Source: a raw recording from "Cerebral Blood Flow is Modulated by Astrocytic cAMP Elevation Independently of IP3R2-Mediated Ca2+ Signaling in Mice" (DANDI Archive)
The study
Astrocytes wrap the brain's blood vessels. The authors ask whether raising cAMP in astrocytes changes vessel diameter, and whether calcium release through the IP3 receptor type 2 (IP3R2) is needed. bPAC, a bacterial enzyme that makes cAMP under blue light, is expressed in mouse cortical astrocytes by AAV.

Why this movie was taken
It is one of many recordings comparing bPAC mice with controls, IP3R2 knockouts and other stimuli; it was not chosen for what it shows. Male bPAC mouse, 11 weeks, ketamine-xylazine anaesthesia; the file's strain field names an Itpr2 mutant line, but the caption does not state knockout, so genotype is unsure. Somatosensory cortex from above, one-photon macroscope; albumin-mScarlet labels plasma. Left: fluorescence. Right: smoothed change from the first 18 s (grey none, white +5%, black -5%). Bright lines along both walls mean widening, dark lines narrowing, one of each movement. Clip 0 to 119.2 s, about 0.8 s per frame (4 raw frames averaged); blue light 18.9 to 19.9 s, whose camera leak can dim all vessels. Small sideways shifts were corrected and broad brightness changes divided out; bleaching background may slowly brighten vessels. Scale not recorded.

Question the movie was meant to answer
Does the diameter of surface vessels change after the light pulse and, if so, which vessels, in what direction and when?

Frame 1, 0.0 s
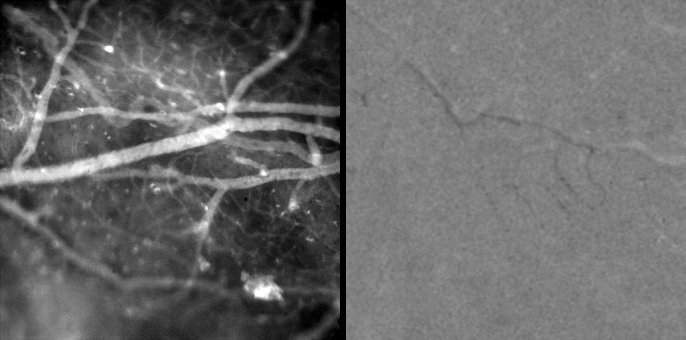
This is the pial circulation over mouse somatosensory cortex, with albumin-mScarlet filling the plasma and outlining each lumen. Arteries with contractile smooth muscle normally set resistance and feed penetrating arterioles, capillaries drain into thinner-walled veins, and astrocyte endfeet line vessels within the cortex. Smooth muscle relaxation widens a vessel and contraction narrows it. Blue light will make bPAC raise astrocytic cAMP, testing whether astrocytes can drive such a change; if so, IP3R2-dependent calcium release is one possible route, though this mouse's genotype is uncertain.

Now, 19 s before the pulse, the vessels are perfused and at rest. The broad bright trunk collecting several branches is probably a vein, and it barely departs from baseline. A dimmer, winding vessel running partly beneath the brighter ones does depart: it is mostly edged by a dark line, with a paler line beside it in places and a paler stretch at one end, while slender twigs looping from it are also dark. Its pattern suggests a pial artery with arteriolar branches undergoing slow spontaneous vasomotion, common under anaesthesia. The one-sided lines fit wall movement or displacement better than clear narrowing, so any light response must exceed this ongoing activity.

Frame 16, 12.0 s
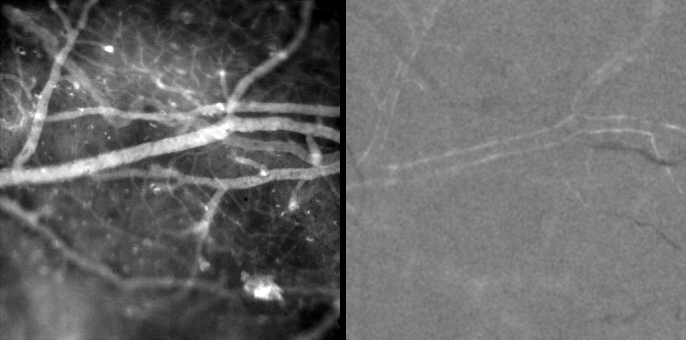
Before any blue light, the plasma signal in the arterial tree rises and falls. The winding artery dims at 6.4 to 7.2 s, fades toward baseline by 8.0 s, then brightens across its whole width by 9.6 s. Its lumen contrast is then about 9% up, yet its width has not grown where the vessel is well resolved, so this need not be dilation. A passing fall in red-cell content would also let more labelled plasma fill the lumen; rhythmic smooth-muscle relaxation stays possible where the vessel is blurred. A looping arteriole flickers, bright at 1.6 s, not at 3.2 s, bright at 4.0 to 4.8 s and dark by 6.4 s, so branches need not share the trunk's timing.

By 12.0 s the artery's brightening has faded, and one stretch near the veins is dark again. From 11.2 s the presumed vein and its tributaries carry bright lines on both walls, a widening of 1 to 2%. Veins have little muscle, so passive filling after an arterial dilation is conceivable, but a breath-related rise in venous pressure could do the same. Neither can be credited to light-driven cAMP; a later response must outlast or exceed these swings.

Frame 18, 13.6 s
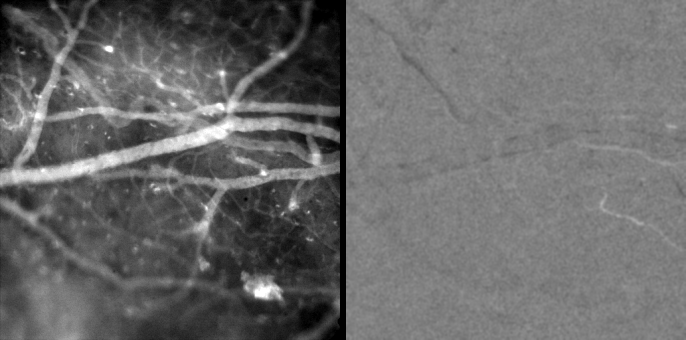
Still more than 5 s before the light pulse, the arterial tree reverses again, now faster than slow muscle tone readily explains. At 12.8 s the presumed winding artery is dark along much of its course. By 13.6 s its stretch beside the veins is pale, while its far upstream part stays dark. A slender arteriolar branch also goes from dark at 12.0 s to bright at 13.6 s. Smooth muscle usually takes seconds to change calibre, so a flip within 0.8 s weakens my vasomotion reading; heartbeat or breathing pulsations sampled too slowly could produce it, as could small wall displacements, since the pale stretch is a single line.

The presumed vein and its tributaries lose most of their paired bright edges over the same step, leaving some edges faintly dark. That quick reversal favours a brief venous-pressure swing or movement over passive filling after arterial dilation. None of this is light-driven, so a genuine bPAC response should be sustained and coherent along a vessel.

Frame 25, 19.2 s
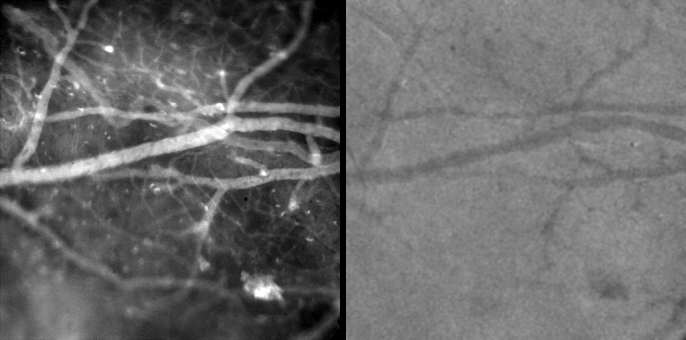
Blue light is now reaching the cortex, so bPAC in astrocytes has probably begun converting ATP to cAMP, but the vessels show no response that can be credited to it. At 19.2 s the veins and their tributaries darken together across their whole width, without paired dark wall lines, and the bright clump outside the vessel network dims too. Plasma loss or constriction would not do this; leaked light from the pulse, diluting contrast most in the brightest structures, would. A true constriction would also be expected to need seconds, as the signal passes from endfeet to smooth muscle.

Until the pulse, the arterial side kept fluctuating. The upstream artery went from dark at 13.6 s to pale at 14.4 s, dark at 16.0 s and pale again by 17.6 s, while a slender arteriole flipped from bright to dark between 13.6 and 14.4 s. These alternations still favour undersampled pulsation or wall movement over slow vasomotion, and set the background a response must exceed.

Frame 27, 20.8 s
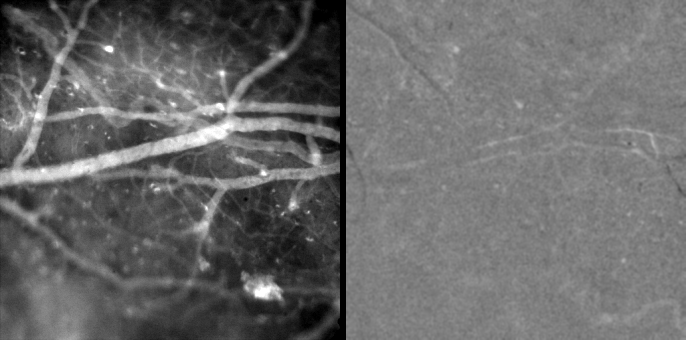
Light has just ended, and any cAMP already made by bPAC has not yet produced a vascular response that stands out from the baseline. The veins largely recover from their whole-width dimming by 20.0 s, and the bright clump outside the network recovers with them. That return, as soon as the pulse ends, supports leaked light rather than constriction.

The presumed artery is still reversing: its stretch beside the veins is dark at 20.0 s and pale at 20.8 s, while the segment further along flips from pale to dark. Its far upstream part carries adjacent pale and dark lines at 20.8 s, better explained by sideways displacement than by a change in tone. Pulsation or movement sampled too slowly remains likely.

At 20.8 s the main vein gains faint bright lines on both walls, and a short connecting vessel brightens. This could be slight venous filling, but similar paired edges appeared at 12.0 s without light. Only persistence over the coming seconds would point to a bPAC effect.

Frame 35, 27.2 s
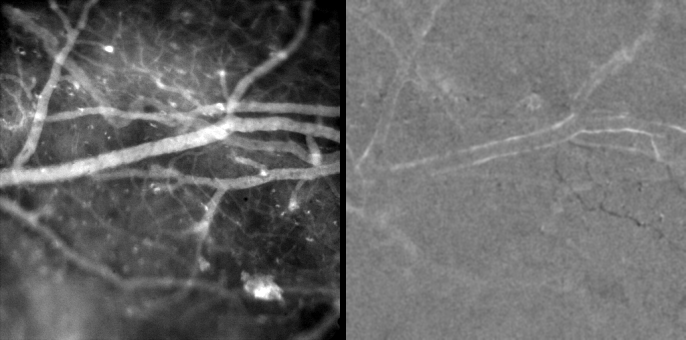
Seven seconds after the pulse, the veins are widening together, though this cannot yet be credited to astrocytic cAMP. Paired bright lines on the main trunk weaken by 23.2 to 24.0 s, so most of the slight filling at 20.8 s did not persist. They strengthen again from 24.8 to 25.6 s, and by 27.2 s the trunk is about 2% and its continuation and junction tributary 2.5 to 3% wider than before the light, with a connecting vessel and a separate vein following. Because veins have little muscle, passive filling is likelier than active relaxation; a rise in venous pressure, perhaps breath-related, could also do it, as at 12.0 s.

The presumed artery is darkened across much of its course at 21.6, 23.2 and 24.8 s, weakest beside the veins at 24.0 s. By 27.2 s most of it is near baseline or faintly pale. The darkening is a loss of lumen brightness without a measurable loss of width, so it may reflect more red cells in the light path rather than constriction. A slender arteriole does the opposite, brightening at 24.0 to 24.8 s and darkening by 27.2 s, so the arterial tree shows no uniform, sustained response.

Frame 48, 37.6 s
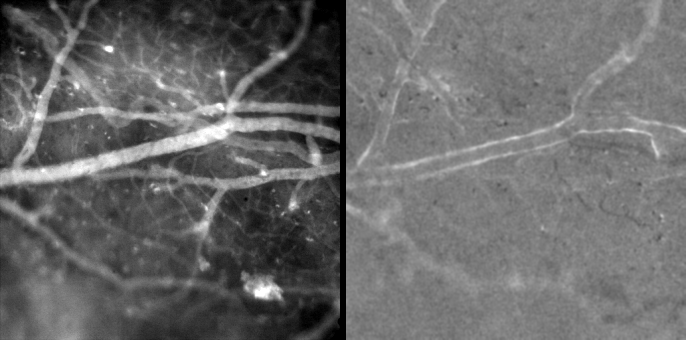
The veins now hold a widening that outlasts any swing before the light, making this the first candidate response, though cAMP need not be its cause. Bright lines run along both walls of the main trunk from 27.2 to 34.4 s, with trunk and continuation a little over 3% wider at 33.6 s. They weaken at 36.0 s without returning to baseline, at about 1%, and recover to 3% at 37.6 s, when the tributary entering at the junction and the vein crossing the upstream artery are also edged on both sides. Bleaching would not produce such a dip and rebound. Thin-walled veins probably distend passively, from raised venous pressure or greater inflow.

The artery shows no matching sustained change. Its upstream course is dark at 30.4 s and bright at 32.0 s, while its stretch beyond the venous junction is bright at 36.0 s and dark at 37.6 s. These flips fill the lumen and do not widen the vessel where it is resolved, so passing changes in red-cell content may contribute, along with undersampled pulsation. In those last frames the veins shrink as the artery brightens, then the reverse; perhaps inflow and venous volume trade within the rigid skull, with heartbeat or breathing superimposed on slower venous filling.

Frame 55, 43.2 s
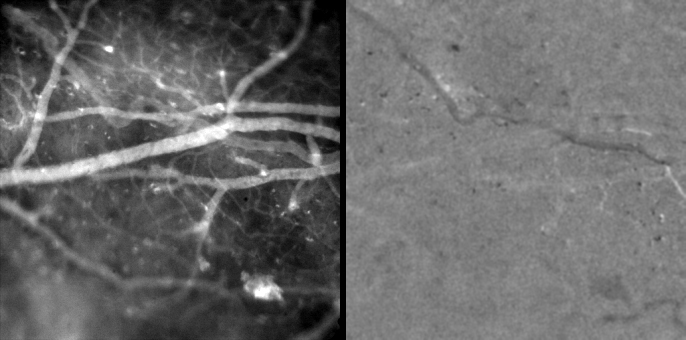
The veins now give up nearly all their widening within one 0.8 s step, while the pial artery dims coherently. The veins' paired bright edges weaken at 39.2 to 40.0 s, return by 41.6 s and largely vanish between 42.4 and 43.2 s, taking the trunk from about 2% wider back to its pre-light calibre. The candidate venous response is therefore sustained but not steady, and a loss this abrupt fits a fall in venous pressure better than a change in wall tone.

The artery is near baseline at 39.2 to 40.0 s, then darkens beyond the venous junction at 41.6 s and along most of its visible course at 42.4 and 43.2 s. Its lumen loses around a tenth of its contrast but does not become measurably narrower, so constriction is not shown; a higher red-cell fraction would also darken it. With the artery dim and the veins emptying together, simple volume trading, which I suggested earlier, is weakened.

Slender twigs go from dark to baseline or faintly pale, and a short branch meeting the artery brightens. About 23 s after light, a cAMP-driven constriction is not supported; similar arterial darkening occurred beforehand.

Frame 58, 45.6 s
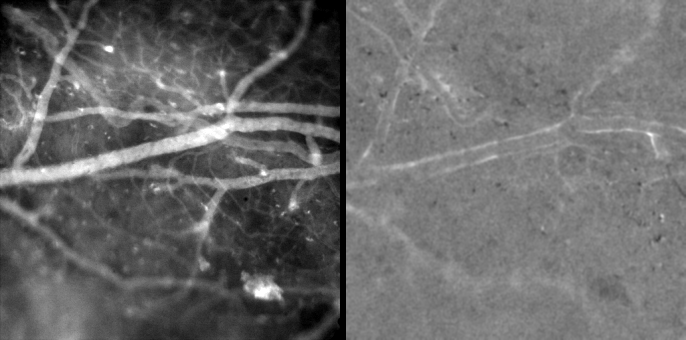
The veins refill from their pre-light calibre to about 2% wider within 2.4 s, while the artery's darkening ends. The main venous trunk regains paired bright edges at 44.8 s, and they strengthen at 45.6 s as the vein crossing the upstream artery, the junction tributary and the connecting vessel join in. Beyond the junction, the artery loses most of its darkening by 44.0 s and has faint pale edges at 44.8 s, but it is only near baseline at 45.6 s. Its upstream course stays dark until 44.8 s, then turns pale in places, mostly in the middle stretch, at 45.6 s.

Restored inflow could passively distend the veins, but they fill before the upstream artery recovers, so a shared pressure swing, perhaps breath-related, remains plausible. The short arterial branch does the opposite, going from bright at 44.0 s to dark at 45.6 s, which argues against a uniform brightness artefact.

The venous widening has now survived a complete interruption, which suggests a lasting raised filling level with brief pressure drops on top of it.

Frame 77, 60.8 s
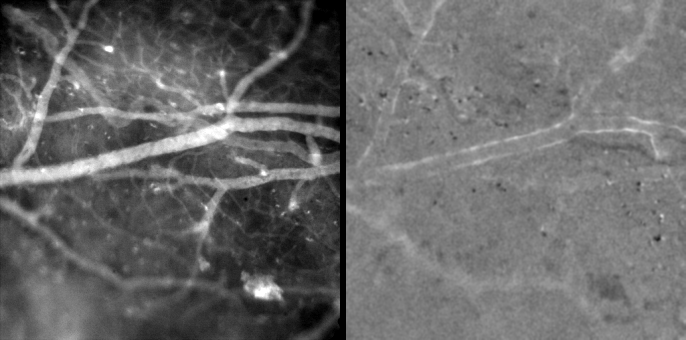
The veins reach their strongest widening so far at 48.0 s, about 28 s after the light, then deflate and refill. At the peak the trunk is about 4% and its continuation about 5% wider than before the light, the vein crossing the upstream artery (the upper-left vein) and the junction tributary about 4%, and the separate, blurrier lower vein about 3%. The paired edges fade through 52.8 s, are almost gone at 56.0 s and return at 60.8 s. That waxing and waning argues against bleaching and suits passive distension under slow swings in pressure or blood volume; a cAMP contribution is unproven.

The artery beyond the junction tends to do the reverse: it is partly dark at 48.0 to 50.4 s, pale along its edges at 52.8 and 58.4 s, and dark again at 60.8 s as the veins refill. This revives some exchange between inflow and venous volume, but the same opposition was present before the light, and compression or displacement by the neighbouring vein could look similar. Upstream, the artery is dark at 51.2 to 52.0 s and pale by 52.8 s, then drifts near or slightly above baseline, so it shows no sustained dilation or constriction.

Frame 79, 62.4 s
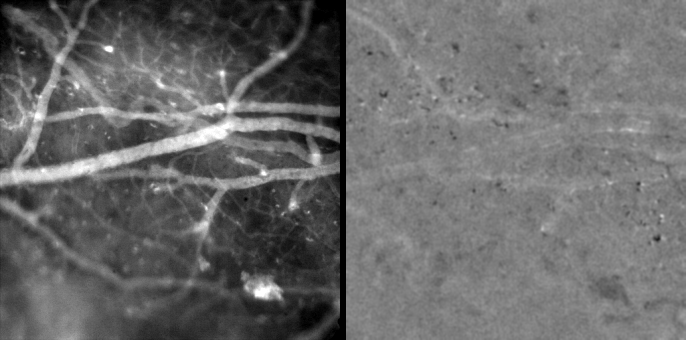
The veins give back their refilling within 1.6 s, about 42 s after the light, so they are not settling at a wider diameter. Paired bright edges on the main trunk and upper-left vein weaken by 61.6 s and are almost gone at 62.4 s, leaving short remnants past the junction. The separate lower vein fades too. A fall this quick and shared fits passive deflation as venous pressure drops, perhaps with breathing, better than a change in wall tone; it also shows that the swings I called slow at 60.8 s include fast ones.

The upstream artery has pale and dark lines side by side at 61.6 s, suggesting displacement, then is faintly pale across its width at 62.4 s, consistent with slight filling. Beyond the junction, the artery loses its darkening as the neighbouring vein shrinks. Both fit volume trading or release from venous compression; neither is yet a sustained response attributable to cAMP.

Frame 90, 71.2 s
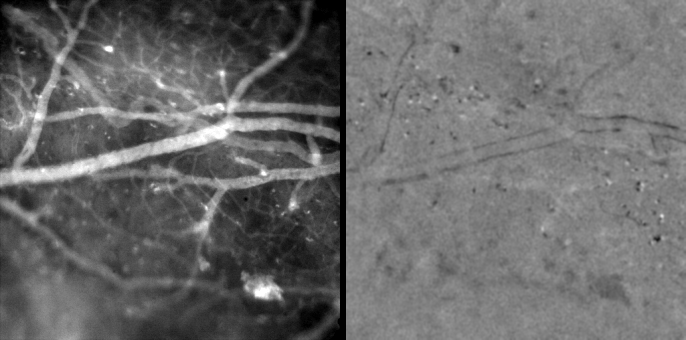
The main veins now narrow below their pre-light diameter, about 51 s after the pulse, reversing the widening that was my candidate response. At 71.2 s paired dark edges mark a narrowing of about 1.3% in the trunk, 3% in its continuation, 2% in the junction tributary and 1% in the upper-left vein that crosses the upstream artery. The separate, blurrier lower vein is still at baseline, so the change is not uniform. The approach is uneven: the continuation narrows at 64.0 to 65.6 s, rebounds to baseline at 66.4 to 67.2 s as the trunk turns briefly pale, then stays narrowed from 68.0 s onward. Shared, two-sided narrowing argues against displacement, and brightening from bleaching would oppose it.

The upstream artery stays slightly brighter to about 68.0 s, then fades toward baseline. With no obvious arterial constriction to cut inflow, a fall in venous pressure, perhaps breath-related, probably lets these thin-walled veins deflate. The continuation's narrowing already spans several frames, but the full pattern must persist before a delayed cAMP effect is worth considering.

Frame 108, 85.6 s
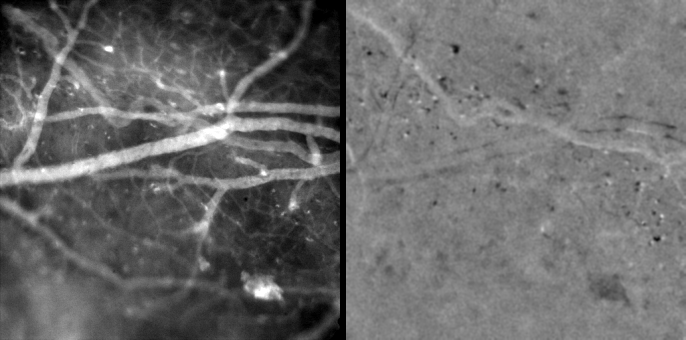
The pial artery now brightens along nearly its whole visible course, the most coherent arterial change so far, beginning about 55 s after the light. It is patchily pale at 73.6 s and bright across its width by 76.0 s. The brightening then lapses only briefly, beyond the junction at 80.0 s and upstream at 80.8 s, and is strong again from 82.4 to 85.6 s. Relaxing smooth muscle is one explanation, but the lumen brightens by roughly a tenth without a measurable gain in width where the vessel is well resolved. A lower red-cell fraction, admitting more labelled plasma, is at least as likely; upstream, where the vessel is blurred, a slight dilation could hide. Delayed cAMP signalling from astrocytes is possible but unproven.

The venous narrowing at 71.2 s did persist: the trunk is about 2% and its continuation about 3.5% below pre-light calibre at 77.6 s, with relief at 80.0 s and easing by 85.6 s. Persistence weakens my breath-related explanation. The narrowing preceded the artery's strong brightening and continues at 80.8 s, so a sustained fall in venous pressure remains plausible. Thin twigs darken at 74.4 to 76.0 s, so the arterial branches do not simply follow the trunk.

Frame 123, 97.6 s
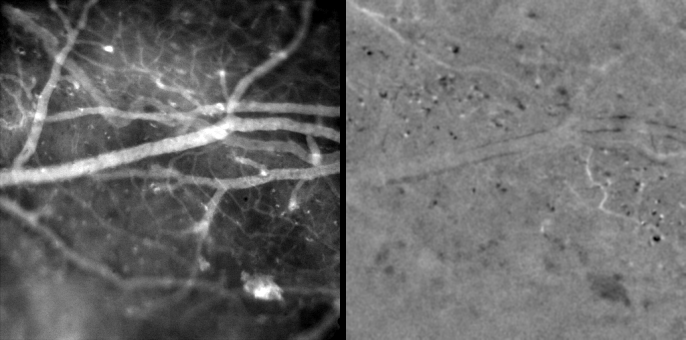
The pial artery's brightening becomes its strongest so far, then subsides unevenly, about 70 to 78 s after the light. It drops near baseline upstream at 88.0 s, brightens along nearly its whole course from 88.8 to 93.6 s, most strongly beyond the venous junction, then fades in its middle stretch by 96.0 s and beyond the junction by 96.8 s. Its far upstream course stays pale through 97.6 s. The lumen gains contrast without widening measurably, so fewer red cells in the light path fits as well as relaxed smooth muscle. The dips at 80.8 and 88.0 s are too few to establish a vasomotion rhythm, and undersampled pulsation could mimic one. Delayed cAMP signalling remains possible but unproven.

The veins stay narrowed, at about 2% in the trunk and 3% in the continuation at 88.0 s, when the artery is least bright. They ease at 89.6 s but are just as narrow at 92.0 s, when the artery is bright again. Their calibre therefore follows no simple relation to the arterial signal, and a separate fall in venous pressure or blood volume is the simplest reading. A thin twig below the junction brightens at 96.8 to 97.6 s, perhaps from slight widening or fewer dye-excluding red cells.

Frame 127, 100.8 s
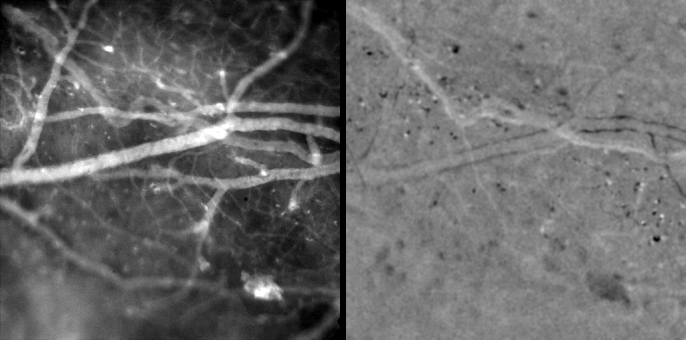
The pial artery is bright again along nearly its whole course, about 81 s after the light, with only part of it having lapsed. It brightens from the middle stretch to beyond the venous junction at 98.4 s; the bend loses the change by 100.0 s and regains it by 100.8 s, while the far upstream part stays bright throughout. A dip and rebound within about 1 s, confined to one stretch, is too quick for a change in smooth-muscle tone and points to pulsation or passing red-cell content on top of a steadier raised signal. As before, the lumen brightens without a measurable gain in width, so dilation is possible but not shown. A slender branch from the artery's bend emerges at 99.2 s and stays bright to 100.8 s, so plasma filling, or slight widening, may now extend into a branch.

The veins remain narrowed, by about 1.6% in the trunk and 3.6% in the continuation at 100.8 s, and a short connecting vessel is dark. Narrow veins beside a bright artery do not suggest reduced inflow; lower venous pressure is likelier. The twig that brightened at 97.6 s was near baseline by 98.4 s, better fitting a brief fall in red-cell content than dilation. Delayed cAMP action remains possible but unproven.

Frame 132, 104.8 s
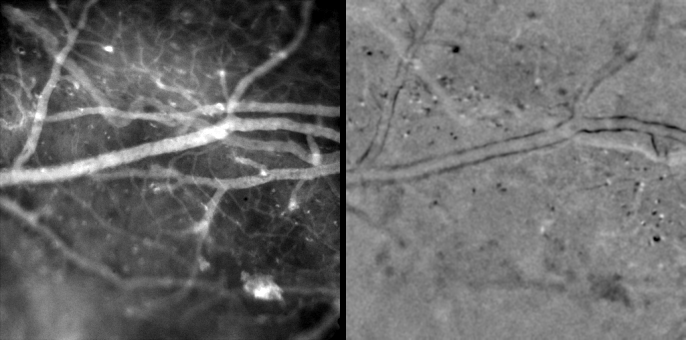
The veins reach their greatest narrowing so far, and it spreads across more of the network, about 81 to 85 s after the light. By 104.8 s the trunk is about 3.5% and its continuation nearly 6% below pre-light calibre, the junction tributary about 4% and the upper-left vein nearly 2%, each edged dark on both sides; the separate lower vein hardly changes. The steady, two-sided progression over some 4 s fits falling calibre, probably passive deflation of thin walls, better than displacement or a single breath.

The pial artery gives up part of its brightening over the same interval. The upstream course peaks at 101.6 s as the middle stretch fades, then declines but stays above its pre-light level at 104.8 s. Beyond the junction it stays bright, weakening briefly at 101.6 and 104.0 s. Lumen brightness alone cannot tell returning smooth-muscle tone from a rising red-cell fraction.

Veins that keep shrinking while the artery dims only partly give no sign of an inflow collapse. Lower venous pressure is likelier, with a modest fall in inflow perhaps contributing; a delayed cAMP effect remains unproven.

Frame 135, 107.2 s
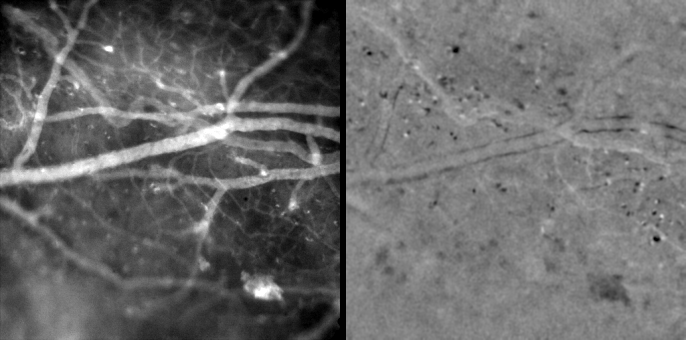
The veins begin to refill quickly, about 86 to 87 s after the light, while the pial artery stays bright with only small fluctuations. Between 104.8 and 107.2 s the trunk recovers from about 3.5% to under 2% below pre-light calibre, the continuation from nearly 6% to about 3%, and the junction tributary from 4% to little over 1%; dark edges also fade on the connecting vessel and the upper-left vein. Recovery shared by connected thin-walled veins fits rising venous pressure or returning volume.

The artery's upstream course brightens slightly by 106.4 s, when the part beyond the venous junction briefly fades, and by 107.2 s nearly the whole course is pale. Beyond the junction the pale signal lies mostly along one wall, so displacement may contribute there. Slender connected twigs looping from this stretch have brightened since 104.0 s and are clearest at 106.4 to 107.2 s; several doing so together suggests slight arteriolar dilation, or a shared rise in plasma fraction, more than chance gaps between red cells.

Veins refilling as the artery stays bright weakens simple volume displacement. Neither change isolates a cAMP effect.

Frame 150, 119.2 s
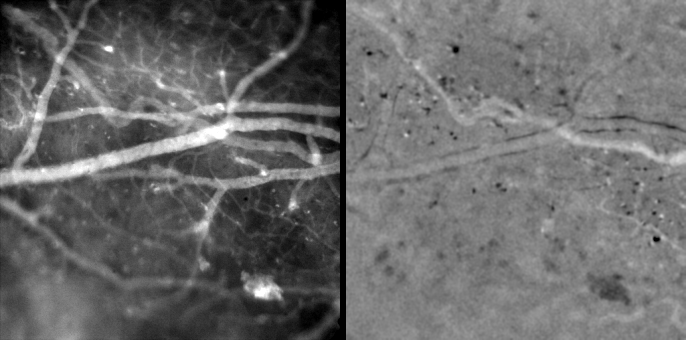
The veins refill almost completely and then collapse again before the clip ends, while the pial artery stays bright throughout, about 99 s after the light at the last frame. By 112.0 to 112.8 s the trunk is back at its pre-light calibre and the continuation within 1% of it; both narrow from 113.6 s, and at 119.2 s they are about 2% and 4% below. Their calibre follows no fixed relation to the artery, so a separate swing in venous pressure or volume remains likely.

The artery brightens at 111.2 s, shows a mostly one-walled line beyond the junction at 113.6 s, fades in its middle stretch at 115.2 s while upstream stays bright, and is brightest beyond the junction at 119.2 s. Even then its resolved stretches are no wider than before the light, so a lasting rise in plasma signal is clear but dilation is not.

Slender connected twigs stay bright together to 113.6 s and again at 116.8 to 118.4 s, fading by 119.2 s. Brightening that lasts several seconds in neighbouring branches fits arteriolar dilation or a sustained fall in red-cell content better than isolated red-cell gaps. Late arterial brightening and venous narrowing follow the pulse, but a cAMP cause is unproven without controls, and IP3R2's role is untested here.

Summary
Smooth muscle tone sets the diameter of pial arteries, while thin-walled veins largely follow pressure and blood volume. Light-driven bPAC should raise astrocytic cAMP, which could alter tone through endfeet. The arterial tree was already fluctuating before the light, reversing within 0.8 to 3 s along whole stretches. Whole-vessel dimming at 19.2 s largely recovered by 20.0 s, as expected of camera leak.

After the pulse, the main veins widened from about 25.6 s and stayed wider to about 62 s, averaging 2% and peaking at 48.0 s (trunk 4%, continuation 5%), with a complete lapse at 43.2 to 44.0 s. They narrowed from 64 to 70 s, reached 3.5% and nearly 6% below pre-light calibre at 104.8 s, recovered almost fully at 112 s and narrowed again. The presumed artery brightened slightly upstream from about 62 s and along most of its course from 76 s, with brief lapses, to the end. Its lumen gained around 10% contrast without widening where it is well resolved, so more plasma and fewer red cells is at least as likely as dilation.

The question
Yes for the veins: they change diameter in two phases, wider from 25.6 to 62 s, then narrower from about 70 s, both beyond the slight widening (1 to 2%) at 11.2 to 12.8 s. The trunk, its continuation and the junction tributary change most; the blurrier lower vein widens but does not clearly narrow, and two other bright vessels running beside the veins stay within about 1%. The artery shows a late, sustained brightening, not a demonstrated dilation, and no prompt constriction.

Other recordings support a link with the pulse, weakly. In a second 1 s recording from this mouse, and in a vessel of another bPAC mouse, early widening of about 2% was followed by narrowing, while vessels followed in one control mouse stayed within about 1% on average. After a 200 ms pulse in this mouse, however, several veins narrowed without first widening, and an artery was already darkening before the light in both its other recordings. In hippocampal neurons a cAMP-driven current peaked about 1.2 s after a brief bPAC pulse and halved in 10 s (PMC8522238), so changes a minute later would need slower downstream steps. With few trials and an uncertain genotype, cAMP and IP3R2 roles remain unresolved.

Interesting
1. The arterial lumen brightens and dims by 10 to 20% in single frames, but reads no wider when bright, while the neighbouring trunk's lumen stays steady. Passing changes in red-cell fraction, or small depth shifts of this vessel alone, may cause this. I am fairly confident that widening is absent in the resolved stretches, not of the cause. Labelled red cells and faster imaging with depth resolution would test it.

2. Slender connected twigs brighten together from about 104 to 113.6 s and at 116.8 to 118.4 s, but only for 1.6 s around 97.6 s. The brief event fits a passing gap in red cells; the longer ones could be arteriolar dilation or a lasting fall in red-cell content. Confidence is moderate. Line scans of red-cell flux and lumen width would separate them.

3. The bright extravascular clump dims steadily after the pulse, by about 0.9% at 60.8 s and 1.6% at 119.2 s, and paired bright and dark spots build up among small vessels. The clump may hold leaked or cell-ingested albumin that bleaches without replacement by flow; the spots may be moving labelled cells or slow tissue shifts. They also appear in the other bPAC recordings and much less in the one control, where brightness and labelling differ. Confidence is low. Macrophage labelling and varied illumination would help.

